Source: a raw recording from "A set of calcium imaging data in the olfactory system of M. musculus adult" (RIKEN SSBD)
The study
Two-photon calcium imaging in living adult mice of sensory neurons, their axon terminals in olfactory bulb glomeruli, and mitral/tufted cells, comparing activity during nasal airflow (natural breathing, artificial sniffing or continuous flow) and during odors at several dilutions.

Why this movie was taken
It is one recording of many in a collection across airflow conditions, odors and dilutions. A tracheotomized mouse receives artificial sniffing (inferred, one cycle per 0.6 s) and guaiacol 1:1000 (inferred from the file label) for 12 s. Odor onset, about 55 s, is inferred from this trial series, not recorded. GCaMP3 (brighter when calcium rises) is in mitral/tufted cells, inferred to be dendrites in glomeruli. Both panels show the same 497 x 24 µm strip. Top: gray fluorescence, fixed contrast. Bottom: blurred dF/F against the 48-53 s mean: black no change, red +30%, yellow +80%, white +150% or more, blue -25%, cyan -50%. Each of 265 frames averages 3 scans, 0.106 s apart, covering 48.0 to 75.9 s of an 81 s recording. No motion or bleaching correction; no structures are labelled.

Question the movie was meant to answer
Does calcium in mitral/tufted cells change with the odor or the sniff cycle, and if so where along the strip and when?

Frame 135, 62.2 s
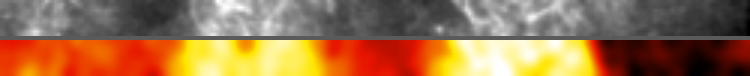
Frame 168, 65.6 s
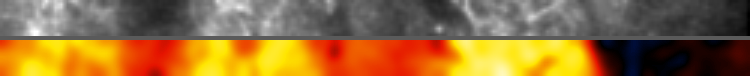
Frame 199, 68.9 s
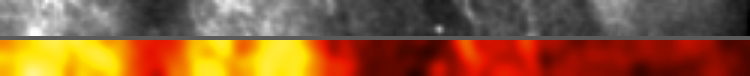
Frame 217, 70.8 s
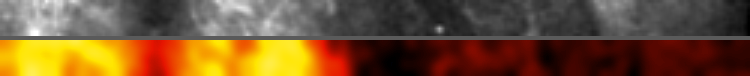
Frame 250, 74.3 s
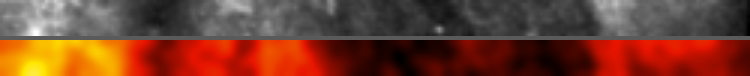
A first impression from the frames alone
A strongly driven territory collapses for part of one sniff at odor offset, then re-ignites. Seen: mid-strip calcium is high at 67.1 s, falls to about +27% at 67.9 s and is back near +80% by 68.7 s, although the equally strong branching dendrites keep draining. The collapse goes far below every odor-period trough (about +60%). Established: mitral/tufted off responses exist, and interneurons can silence output neurons briefly. Inference: odor-driven excitation stops and a second drive takes over after a gap of less than a second. Candidates are release from inhibition, a receptor off response, or odor desorbing from the nasal lining. Simple flushing by clean air does not easily fit, because the first clean sniff would cut calcium by tens of percent while later sniffs cut it by only 13-20%. The notes say the timing repeats in three other trials.

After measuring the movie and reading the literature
Odor-driven glomerulus pauses, then restarts in opposite sniff phase
In four repeats from one imaged field, when a 12-second odor ends, the output-cell dendrites of one patch in the mouse smell centre lose their sniff-by-sniff drive for a fraction of a second, then light up again for several seconds with a weaker rhythm in a nearly opposite phase of the sniff.

What cannot be tested comes first. Every movie available has the same field, odor, dose and duration, so the cause of this event, its dependence on odor duration and its presence in other glomeruli are open. What follows concerns one territory in four trials.

Mitral and tufted cells relay each sniff of an odor from the glomeruli of the olfactory bulb. Guaiacol drives two bright territories sniff by sniff for about 12 s. At offset they part company. The branching territory drains. The mid-strip territory falls from +93% to +27%, well under its ordinary between-sniff troughs of 55 ± 5%, then climbs back to about +80% and fades over several seconds. All four trials show this, with a dip of 27-30% at 12.37 s after the odor response began, although onset ranged over 1.4 s. Fine dendritic texture during odor and rebound matches (r = 0.87-0.91), so the same structures respond twice.

The word 'collapse' overstates the dip. In three trials calcium falls no faster than after an ordinary sniff (0.48-0.53 s against medians of 0.44-0.45 s). In the main trial it falls slightly faster (0.38 s) than any of 14 odor cycles, so a little active silencing is not excluded. A partial-sniff bump precedes the dip, and the modelled drive is absent for about 0.2-0.3 s.

The restart is more interesting. For two seconds it has only 4-5% sniff modulation against 28% during odor. The rhythm that returns is shifted by 139-143 degrees from the odor phase and by 168-176 degrees from the clean-air phase before odor, in 4 of 4 trials and in both display panels. The airflow-driven right territory meanwhile returns to within 4 degrees of its pre-odor phase. Not everything is specific: the branching territory's small remaining ripple also shifts, by 50-56 degrees. Averaging three scans gives nearly six frames per sniff, which cannot create a phase change confined to some territories. I put replacement of one drive by another at about 85%.

What supplies the second drive is inferred. Release from odor-evoked inhibition or another off response is my choice at about 50%. Residual odor leaving the nasal lining is close, at about 38%, because clean inhalations would dilute it and produce the near-opposite rhythm. Its weakness is that the equally driven branching territory does not restart, though receptor affinity could explain this.

Off responses in the bulb are known. The nearest paper opened, PMC13066794, reports persistent off activity in mitral/tufted glomerular dendrites, mostly in glomeruli different from the ON ones. What remains new is the sequence within one territory and its phase change. The source paper could not be opened, and its Figure 5 series may already plot these traces.

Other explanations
1. Odor desorbing from the nasal lining or dead volume, diluted by each clean inhalation (about 38%). For: predicts a trough at inhalation, hence the near-antiphase rhythm, and a slow decay. Against: the equally driven branching territory does not re-ignite (4 of 4), and a gap before regrowth needs a non-monotonic dose response here. Different receptor affinity could supply both. Untested.
2. Brief active inhibition deepening the dip (about 15%). For: trial 19's fall is slightly faster than its odor cycles. Against: 3 of 4 trials are no faster than ordinary decay.
3. Brief dip and return of odor in the line (about 5%). Against: branching and gap territories do not return. No concentration record.
4. Skipped or altered artificial sniff (below 5%). Against: right-territory peaks continue at 0.6 s and keep their pre-odor phase.
5. Movement, focus, display, or light from the left territory (below 5%). Against: matched fine texture and small shifts; the post-odor rhythm in mid is 1.7-2.4 times larger than in left and 50-71 deg away from it.
6. Event fixed to recording time (excluded): dip follows onset across 1.4 s of jitter. An event timed from onset is not excluded, because duration never varies.

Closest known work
- PMC13066794 (opened passages), nearest: mitral/tufted glomerular dendrites in awake mice show persistent OFF responses, largely in ensembles different from and anticorrelated with ON responses; release of inhibition is suggested. Same: off activity lasting seconds in the same compartment. What is left as new: one territory strongly ON and then OFF, with a sub-sniff gap and a sniff-phase change under artificial sniffing.
- PMC3578271 (opened passages): OFF responses in 3% of juxtaglomerular cells and 2% of glomerular regions, shown by varying duration to follow offset. The passages show no ON-gap-OFF sequence or phase change.
- PMC8059884 (opened passages): glutamate input to mitral/tufted dendrites can outlast odor or rise slowly and matches postsynaptic calcium. It supports a sensory-input origin as a rival.
- PMC6397952 (opened passages): some mitral/tufted cells respond to a fall in concentration.
- PMC3610170 (opened passages): apparent offset responses can come from sniff bursts in awake mice; sniff timing here is steady.
Only passages were read, so the same sequence may appear elsewhere in these papers.

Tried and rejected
- Special fast silencing: not found in 3 of 4 trials; trial 19 is slightly faster than ordinary decay. A check's earlier decay estimate for trial 20 (0.95 s, started on a plateau) is replaced by a check's uniform measure.
- Missed or shifted sniff: right territory's rhythm is continuous and in its pre-odor phase.
- Different overlapping dendrites, motion or focus: texture match with a shift control, and registration.
- Colour-scale decoding or clipping as the source of the phase change: gray panel gives the same shift within 2 deg.
- Light bleeding from the left territory: amplitude and phase differ.
Measurements against my reading: the branching territory, which does not re-ignite, also shifts phase by -50 to -56 deg; the right territory shifts by +26 to +30 deg between odor and after; left-territory rhythm is weak (1.5-3.5 times off-frequency); trial 19's fast decay.

